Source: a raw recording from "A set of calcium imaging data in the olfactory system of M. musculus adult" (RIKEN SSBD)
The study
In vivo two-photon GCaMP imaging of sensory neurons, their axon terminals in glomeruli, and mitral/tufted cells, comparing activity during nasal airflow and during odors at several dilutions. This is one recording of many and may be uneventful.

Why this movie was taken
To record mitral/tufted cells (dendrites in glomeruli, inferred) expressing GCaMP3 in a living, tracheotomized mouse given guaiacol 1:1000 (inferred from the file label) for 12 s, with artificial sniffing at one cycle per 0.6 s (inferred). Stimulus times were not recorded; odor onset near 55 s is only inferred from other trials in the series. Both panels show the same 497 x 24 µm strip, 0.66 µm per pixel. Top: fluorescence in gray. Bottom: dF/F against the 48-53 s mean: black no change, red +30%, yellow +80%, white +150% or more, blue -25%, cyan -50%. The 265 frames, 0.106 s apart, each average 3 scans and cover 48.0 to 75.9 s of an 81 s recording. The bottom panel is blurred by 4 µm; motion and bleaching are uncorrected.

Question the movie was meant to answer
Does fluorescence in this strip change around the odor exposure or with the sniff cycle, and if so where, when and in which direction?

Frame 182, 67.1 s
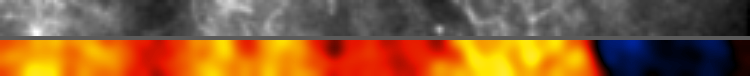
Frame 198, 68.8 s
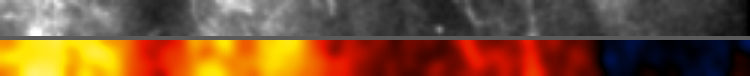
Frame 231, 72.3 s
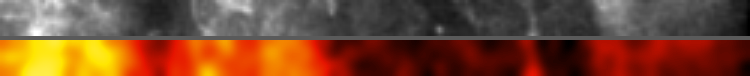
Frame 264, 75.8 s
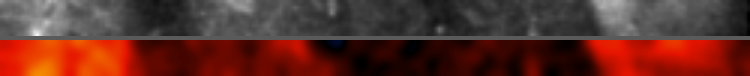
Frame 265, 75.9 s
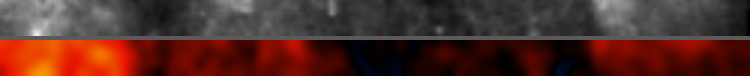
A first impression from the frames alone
Airflow-driven activity is stronger after odor than before it, with a raised mean, most clearly in the region's core. Frames: before odor this region goes clearly above and below baseline on each sniff. After odor its peaks are higher (70.3, 71.0, 75.8 s) and most later troughs hardly go negative. At 70.3-71.0 s the rise is strongest in an inner core and a strip at the border; at the 69.5 s trough the rim is below baseline while the core is near it. The notes give peaks of about +27-29% against about +10% before odor, after a reduced swing during odor. Inference: an odor that barely excites this region changes its gain for at least 8 s. Candidates are release of presynaptic inhibition on sensory axons, disinhibition of mitral/tufted dendrites, altered receptor sensitivity, or a trace of odor that drives it weakly. Gain (swing) and offset (mean) may have different causes.

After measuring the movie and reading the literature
Sniff-driven brain signal grows after odor ends
In one part of a mouse's smell center that pulses with each puff of air through the nose, the pulses shrink while an odor is present and then become about one and a half times as large as before it, for at least seven seconds, in four of four trials of the same field, with the cause unknown.

At the right end of this strip lies a region, about the size of a glomerulus, whose calcium signal pulses with every artificial sniff. The first reader claimed that the pulsing is stronger after guaiacol than before it. It is: in four trials of this field, 41 of 41 cycles after odor swing more, and have a higher mean, than any cycle before odor in the same trial.

What would show a neural cause is missing: clean-air trials, a flow record and axon imaging are not in the dataset's list. The cause is therefore untested.

What is seen: before odor the signal swings by 0.21-0.22 dF/F per 0.6 s cycle. At onset the mean jumps by 0.16-0.19 and decays almost to baseline over 11 s, so the odor does excite the region, briefly. The swing meanwhile falls to about 0.16 (below every earlier cycle in 53 of 60 cycles) and its peak comes 26-32 degrees earlier. Within two seconds of offset the swing climbs to 0.32-0.33 and the mean to about +0.14, and they stay nearly flat for 7 s, to the end of the excerpt. Recovery is not seen, but each trial starts again from the small swing.

Two details change. Growth is not concentrated in the core: core, rim and border grow by 1.44-1.61. And a 1.5-fold stretch about an inferred floor near -0.27 reproduces swing and mean together, so two mechanisms are not required. A raised mean alone is not enough: just after onset the mean is equally high but the swing is half. No clipping was found, and averaging and display scaling cannot make a ratio that changes at offset. Depth was not measured.

The leading explanation (about 40%) is suppression of airflow-driven input during odor and overshoot afterwards. A changed nasal flow (about 30%) is close behind: the step is flat, and columns 85-108 also swing 1.3-1.8 times more after odor, though about half a cycle out of phase with before, while columns 118-138 swing less. Residual odor (about 25%) is weakened by the flat plateau while other regions' means fall by about half, but the left end stays high and weak odor can excite where strong odor suppresses.

The source text is unavailable, and the probable source could not be found in the search. The nearest paper opened, on artificial inhalation, reports small transients just after odor and blames incomplete clearance; others report rare, transient OFF responses and airflow-driven basal activity. In the passages read, none describes a sustained scaling of the airflow rhythm. All trials come from one field and one odor, so generality is unknown.

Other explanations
1. Nasal flow or pressure differs after odor, e.g. valve switching (about 30%). For: fast step to a flat plateau; swing also rises at columns 85-108 (1.3-1.8x), 55-75 (1.04-1.9x), 0-45 and 150-190 (both small). Against: columns 118-138 fall from 0.031-0.045 to 0.010-0.024, near the noise limit, and 55-108 change phase by about half a cycle. These regions are recovering from odor, so neither side is decisive.
2. Residual guaiacol drives R weakly (about 25%). For: columns 0-45 are still at +0.58-0.66 at the end; a weak dose can excite where a strong one suppresses (non-monotonic glomeruli, PMC11908152). Against: R stays flat while columns 150-190 fall from 0.14-0.17 to 0.06-0.08 and 85-108 from 0.66-0.79 to 0.32-0.41. Needs saturation at trace dose; calcium decay is not odor concentration.
3. Focus, motion or bleaching (under 5%). Lateral shift after odor 0.06 pixel or less along the strip in R, 0.16 or less at the bright landmark; step locked to an offset that varies by 1.3 s between trials. Depth not measured.
4. Light spread from neighbors (under 5% for swing; may add to the mean). Columns 150-190 swing only 0.037-0.047 after odor.
5. Processing (under 2%). No clipped or saturated pixels in R before or after. Averaging 3 scans lowers peaks equally at a fixed period; blur mixes neighbors only at the edges; black-level subtraction changes dF/F size but not the ratio. The excerpt ends at 75.9 of 81 s, so recovery is unseen, and nothing before 48 s is seen.

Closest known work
Nearest: PMC6597857 (opened): artificial inhalation with two-photon imaging; small transients right after odor, attributed to incomplete clearance, and rare clean-air responses. Same: enhanced post-odor inhalation response. Differs: a small transient, not a 1.5x plateau. What is left as new is the sustained, uniform scaling after a reduced, phase-advanced rhythm.
PMC3578271 (opened): OFF responses in 3% of juxtaglomerular cells and 2% of glomerular regions. Same: rise at offset. Differs: transient, no sniff-rhythm gain.
PMC13116878 (opened): airflow contributes to basal glomerular activity; cites airflow responses in about 50% of axon glomeruli and 80% of mitral-dendrite glomeruli. Differs: no post-odor gain in passages read.
PMC3610170 (opened): apparent offset responses from sniff bursts and larger sniffs in awake mice. Differs: sniffing here is artificial.
PMC11908152 (opened): non-monotonic glomeruli and interglomerular inhibition. Differs: no post-odor airflow gain in passages read.
PMC3027679 (opened): flow rate alters some cells' spontaneous activity, not slow LFP. Differs: no post-odor comparison found.
PMC4585128 (opened, a check, searched words not found; abstract only): habituation after long odor, opposite sign.
PMC7335155 (opened): antagonism in mixtures, no aftereffect in passages read.

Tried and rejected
Core-specific gain: rejected. Slow drift: rejected; the change is a step at offset, flat on both sides. Indicator nonlinearity from a raised mean: unlikely; same mean at onset with half the swing. 'Barely excited by odor': rejected, 4 of 4. The claim that other regions do not swing more after odor: withdrawn; most do, with small amplitudes and different phase. Registration shift of about 14 pixels late in odor is a false match to the bright neighbor and was not used. Post-minus-pre phase shift: unresolved, +19 to -46 degrees depending on assumed period. Trial 18 not available.

